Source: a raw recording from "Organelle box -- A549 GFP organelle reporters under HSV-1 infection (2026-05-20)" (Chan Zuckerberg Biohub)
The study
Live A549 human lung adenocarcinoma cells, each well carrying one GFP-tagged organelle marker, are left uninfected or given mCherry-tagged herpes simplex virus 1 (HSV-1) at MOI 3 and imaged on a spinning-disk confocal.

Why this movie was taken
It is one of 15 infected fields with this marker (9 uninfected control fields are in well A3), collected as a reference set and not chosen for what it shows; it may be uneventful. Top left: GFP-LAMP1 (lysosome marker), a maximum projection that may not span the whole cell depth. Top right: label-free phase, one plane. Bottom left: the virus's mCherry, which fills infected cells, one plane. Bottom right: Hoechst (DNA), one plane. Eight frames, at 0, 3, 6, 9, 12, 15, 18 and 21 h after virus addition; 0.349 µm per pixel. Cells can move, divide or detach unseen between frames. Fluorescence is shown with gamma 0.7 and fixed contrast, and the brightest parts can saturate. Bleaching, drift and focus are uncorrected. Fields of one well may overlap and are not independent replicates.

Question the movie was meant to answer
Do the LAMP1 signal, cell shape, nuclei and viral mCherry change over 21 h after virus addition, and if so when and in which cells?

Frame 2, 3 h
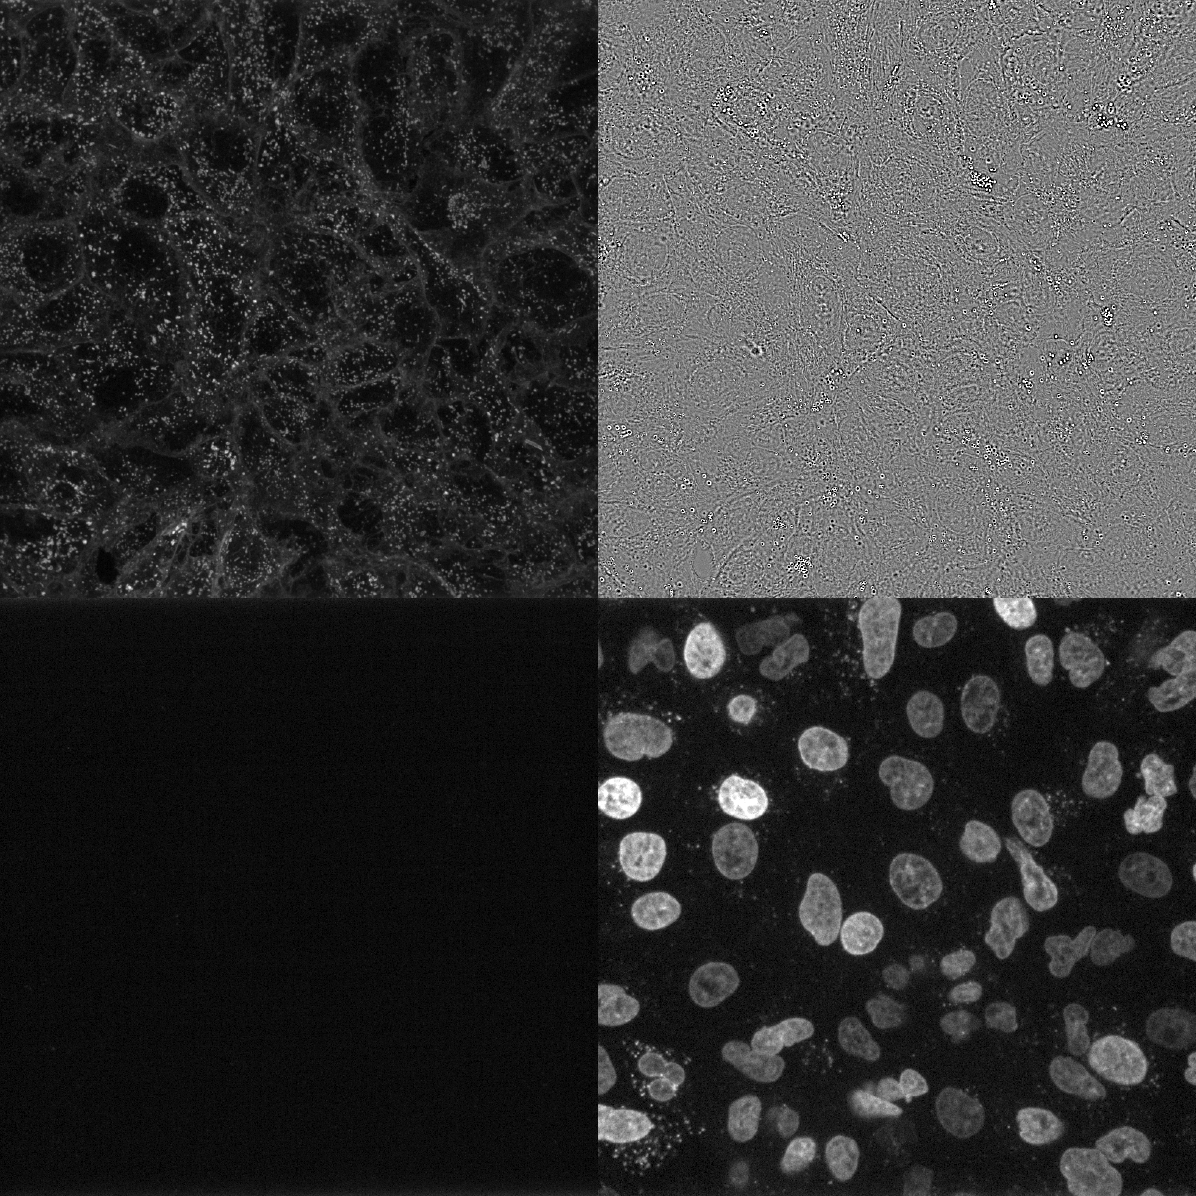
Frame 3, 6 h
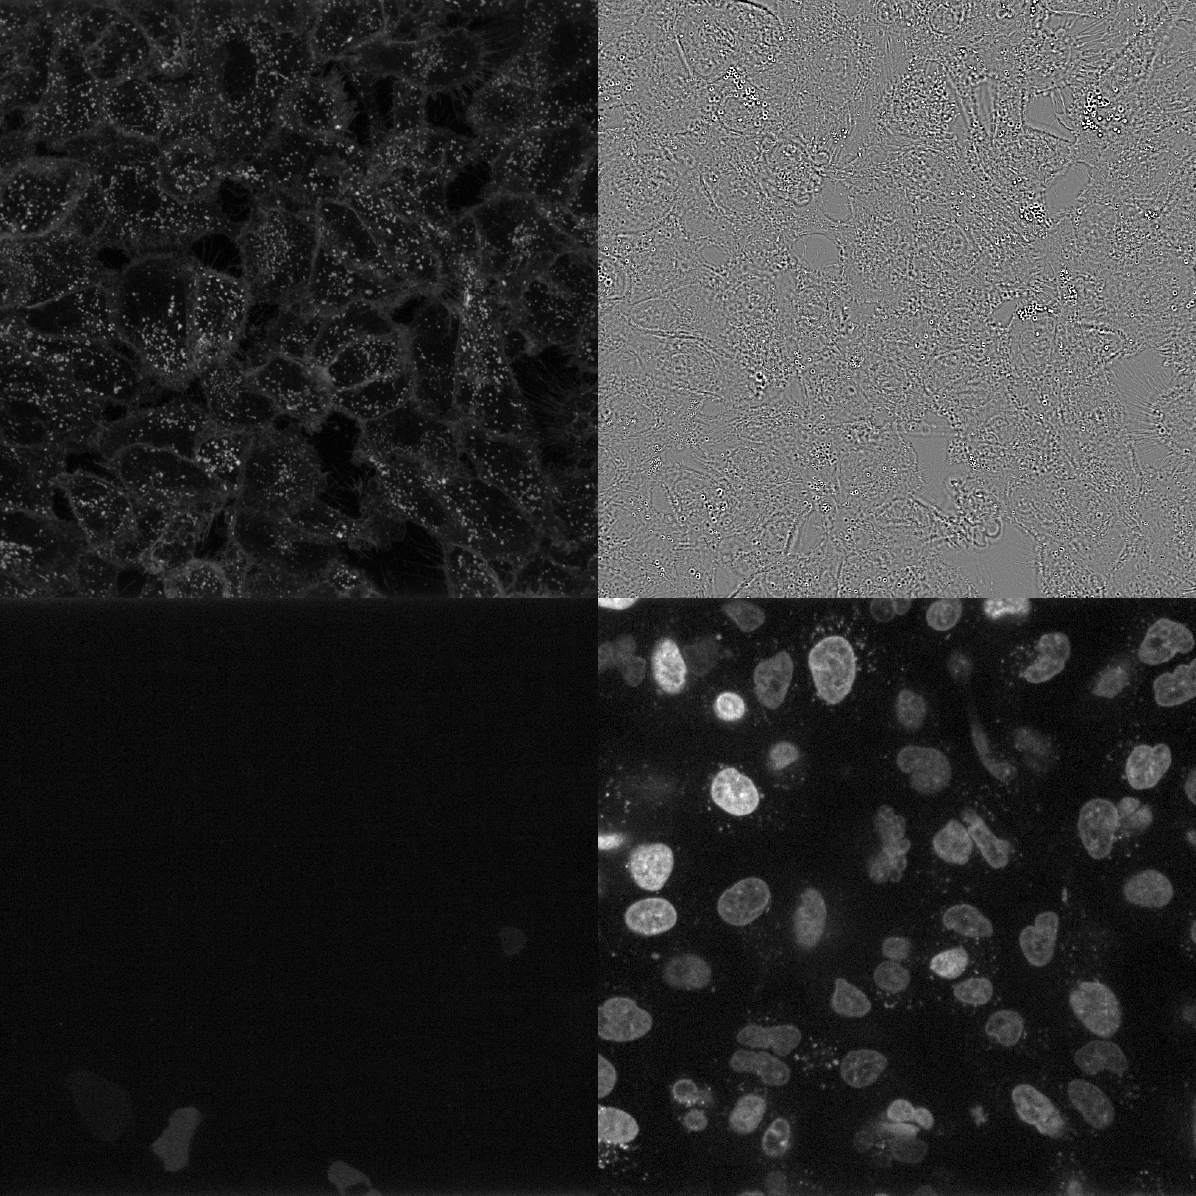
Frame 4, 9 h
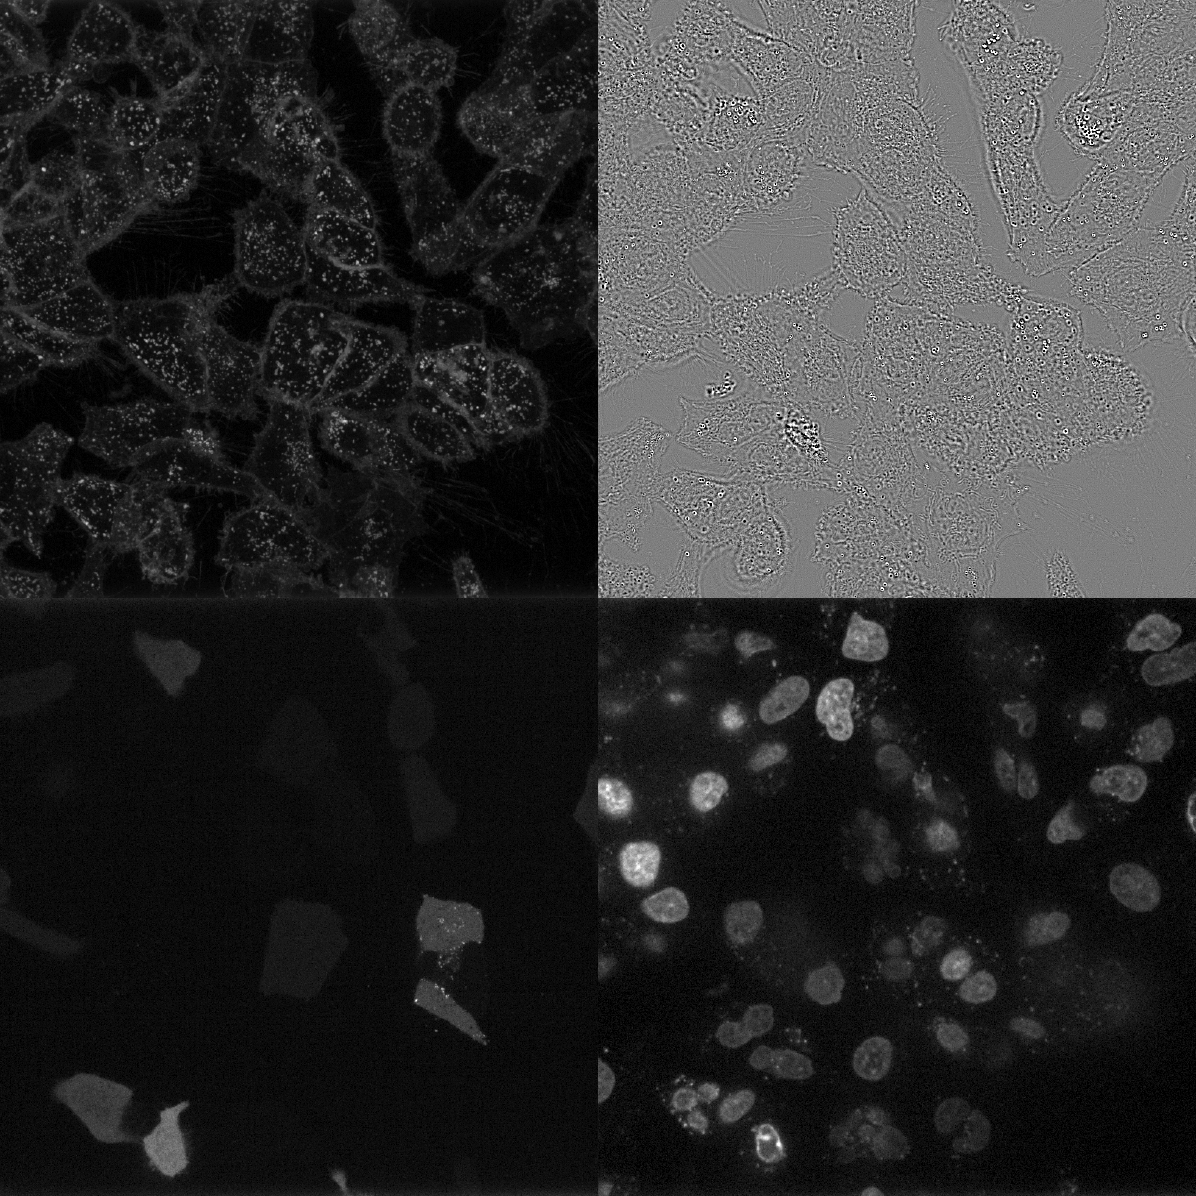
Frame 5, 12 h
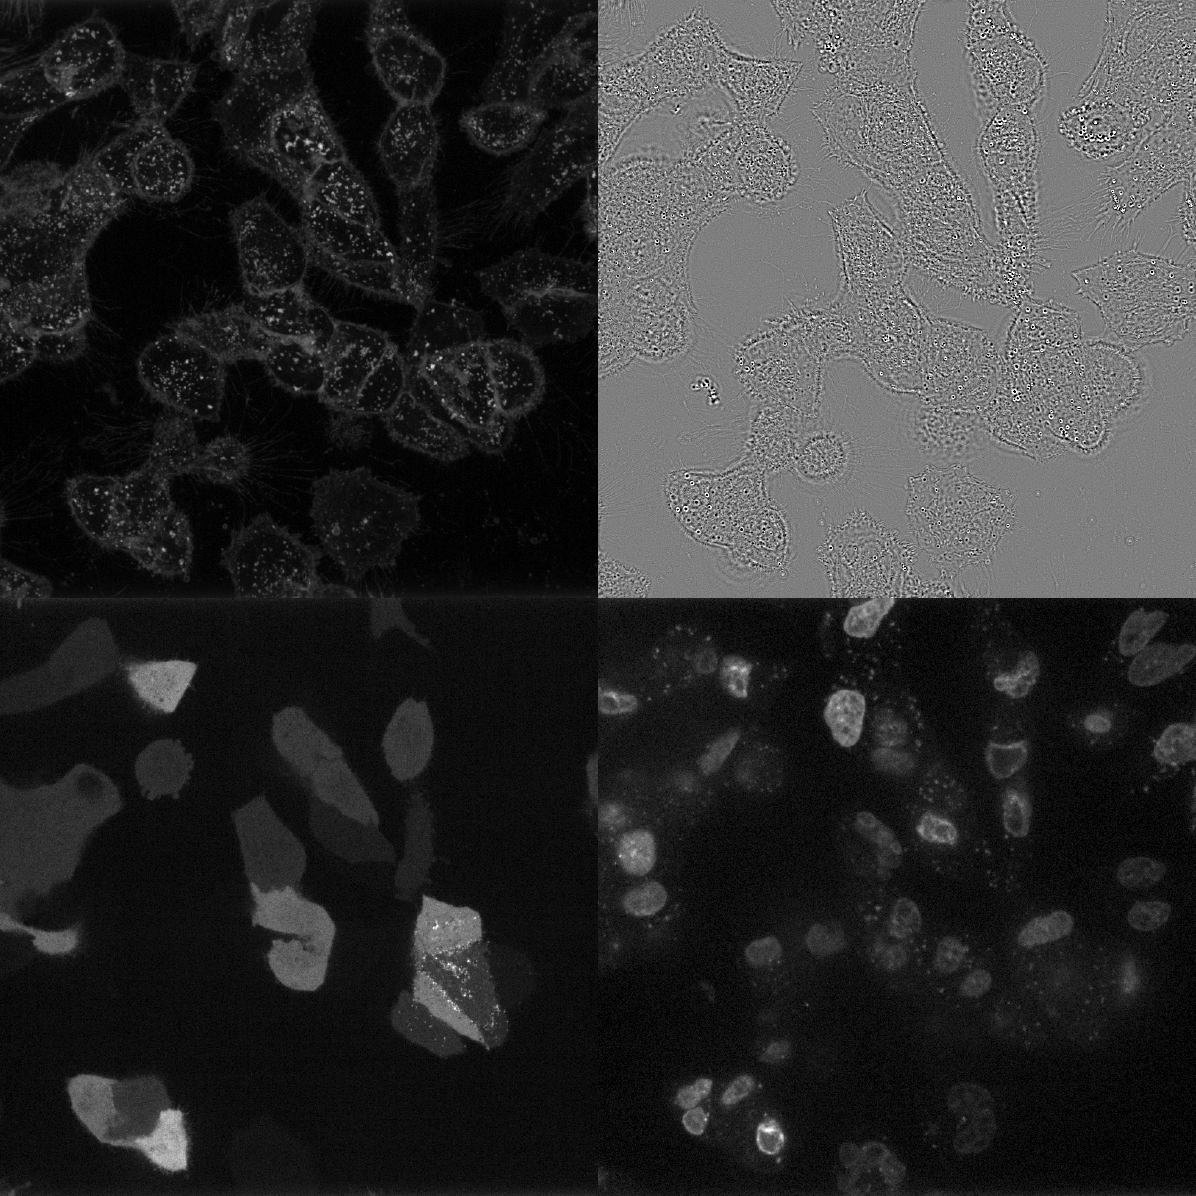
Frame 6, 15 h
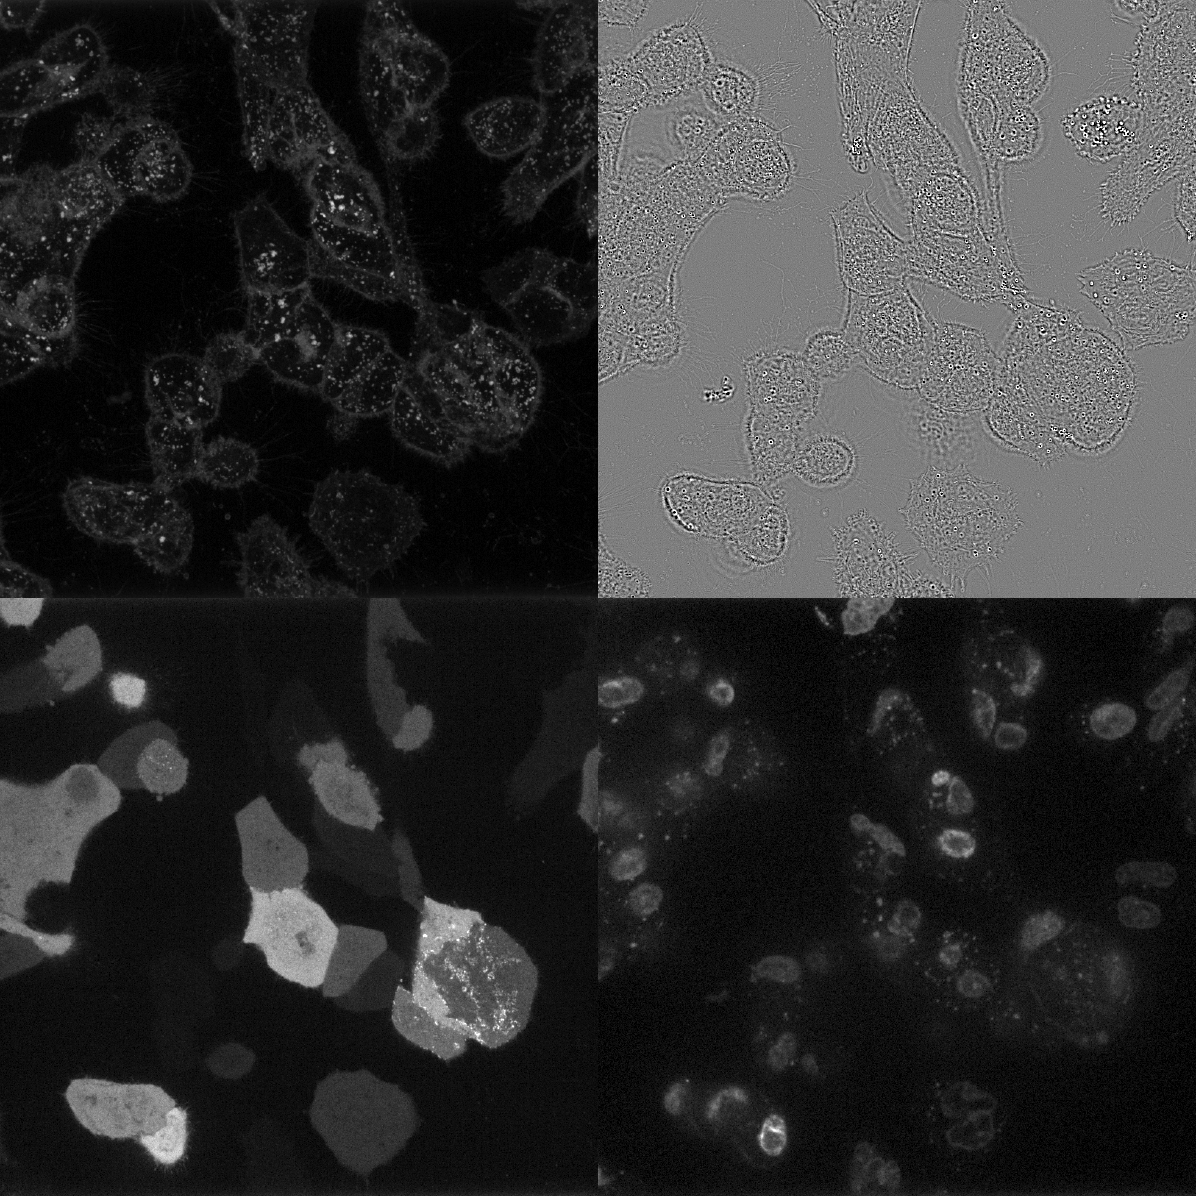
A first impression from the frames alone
The sheet retracts collectively before most of its cells show viral mCherry. The frames show gaps and retraction fibres at 6 h, when only four cells carry distinct mCherry, and broad contraction at 9 h while many retracting cells are negative or barely positive. Some of these cells turn positive later, so mCherry may lag an earlier viral effect such as immediate-early or virion proteins acting on adhesion and cytoskeleton. Alternatives are a paracrine signal, mechanical pulling by contracting neighbours, or a well effect. Uninfected fields noted earlier spread instead, but they were sparser and came from one other well. Mechanical coupling would explain why negative cells contract together.

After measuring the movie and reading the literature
Cell sheet pulls apart before virus marker appears
In four fields of one herpes-infected well, gaps opened in the lung-cell sheet at 6 hours, when 12 of 191 scored nuclei showed the virus's red marker, and spread at 9 hours, when 56 of 187 did; most cells turned red later, so the marker probably lags an ordinary effect of infection, but pulling by infected neighbours is not ruled out.

The tests that would decide the cause could not be run: no immediate-early stain, inactivated virus, conditioned medium or density-matched mock exists. Two that could be run give no support to a simple cell-by-cell version. Negative cells beside gaps at 9 h turned positive by 12 h about as often as those away from gaps (24 of 40 v 19 of 39), and at 6 h gaps lay nearer to positive cells than chance in two of four fields.

The observation itself holds. The main sheet covers the field at 0 and 3 h, opens small gaps with retraction fibres at 6 h (cover 0.976), and draws into cords by 9 h (0.814) and 12 h (0.660). Across four infected fields, 12 of 191 scored nuclei are mCherry-positive at 6 h and 56 of 187 at 9 h; at 9 h, 78 of 131 negative nuclei already have open space nearby. The lag is weakest in B_3_14. All four fields come from one well. Two uninfected fields from another well close their gaps instead; they began sparser, though one reached full cover with 57 and 54 nuclei without reopening.

Could display or projection have made this? Not the gaps: phase shows them too. For mCherry, single-plane sampling may hide some positives, and haze inflated my first late counts (96-100%). After removing gap background, 85-97% of cell area and 125 of 131 nuclei are positive at 21 h, still an upper estimate. Three-hour frames and automatic links limit cell-by-cell claims, and nuclei scored drop with time.

The most likely reading is that most cells were infected and this reporter becomes visible late and unevenly, as published for another mCherry HSV-1. That is inference: the promoter is unstated, and cells turning positive late may be second-round infections. Pulling through junctions is the main rival: a cell's own mCherry did not predict its open space at 6 or 9 h, and by 12 h the negatives had more of it. Against it, 27 of 44 gaps at 6 h were over 15 µm from any positive cell.

The proposed viral proteins are untested and the literature is divided: ICP0 dismantles microtubules, yet rounding usually starts as late gC appears, and a mutant poor in late proteins lacks cytopathic effect in fibroblasts. The nearest paper is PMC7948757; cytopathic effect from 8-10 h is reported in HeLa. What remains is a timing detail of a known effect in A549. Its practical use: mCherry-negative cells in these fields should not serve as uninfected controls.

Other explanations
1. Mechanical pulling by contracting infected neighbours (about 25% as the main cause). For: cells retract as joined cords; open space is not tied to a cell's own mCherry at 6 or 9 h; gaps are nearer to positive cells than chance in main and B_3_15. Against: not so in B_3_13 and B_3_14, and 27 of 44 gaps at 6 h lie over 15 µm from any positive cell.
2. Soluble signal, or something in the inoculum (about 8%). For: many gaps are far from positives; nuclear Hoechst falls from 0 to 6 h before mCherry (main median 81 to 42), but also in control A_3_4 (90 to 60), not A_3_0. Against: nothing direct; no conditioned-medium or inactivated-virus control.
3. Well or density effect (about 4%). For: one well per condition; controls began sparser (34 and 29 nuclei v 64-68). Against: A_3_0 reached full cover with 57 and 54 nuclei at 18 and 21 h without reopening, though only briefly watched.
4. Positives hidden by the single mCherry plane or detection limit (about 3% as the whole answer). For: one plane. Against: background-subtracted maps show cells of one or two units yet add few.

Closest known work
Nearest: PMC7948757 (passages read): dual ICP0/gC reporter HSV-1 at MOI 3 in fibroblasts. Same: asynchronous stages in one population, shape change tied to viral stage. Differs: rounding usually starts at stage 3, when late gC-mCherry appears and ICP0 is already expressed; single cells, not a sheet. Left as new here: a time course of sheet cover against mCherry onset in confluent A549, from one well.
PMC6249643 (passages read): HSV-1-GFP in HeLa at MOI 10, cytopathic effect from 8-10 h. Same: similar timing, live. Differs: constitutive reporter; no sheet, and no test of reporter-negative cells in the passages read.
PMC5671993 (passages read): mCherry HSV-1 at MOI 5, more than 3 h spread in onset. Same: staggered mCherry. Differs: no shape measurement seen.
PMC10317221 (passages read): HSV-1 cytopathic effect as rounding and broken contacts; a mutant with late translational shutoff lacks it in fibroblasts. Differs: not a sheet time course; points to late proteins.
PMC2882321 (passages read): ICP0 dismantles microtubules in Vero cells; possible mechanism, not sheet retraction.
PMC3698045 (passages read): HSV-1 in A549, differences at 12 and 24 h, data not shown.

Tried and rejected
Fixed mCherry cut-off at late times: rejected, since haze in gaps crosses it; replaced by per-frame gap background. It had given 30 of 45 v 21 of 38 negative nuclei turning positive, now 24 of 40 v 19 of 39 (links within 40 px) or 10 of 20 v 14 of 25 (within 20 px); at cut-off 5, 18 of 40 v 14 of 39. Links are automatic and unchecked by eye. First gap distances used a wide margin that dropped edge cells; repeated with a narrow one, the main-movie count stayed 12 of 18. Hoechst rim-to-centre ratio as an independent sign of infection: failed to pick out marginated nuclei visible by eye, so its null means nothing. Near-gap v far zones: richer in positive area near gaps at 6 h in all three fields tested, from one to four cells each. Per-cell area v mCherry onset was not measured; outlines were not reliably segmentable. Not runnable here: density-matched mock, inactivated virus, conditioned medium, immediate-early staining.

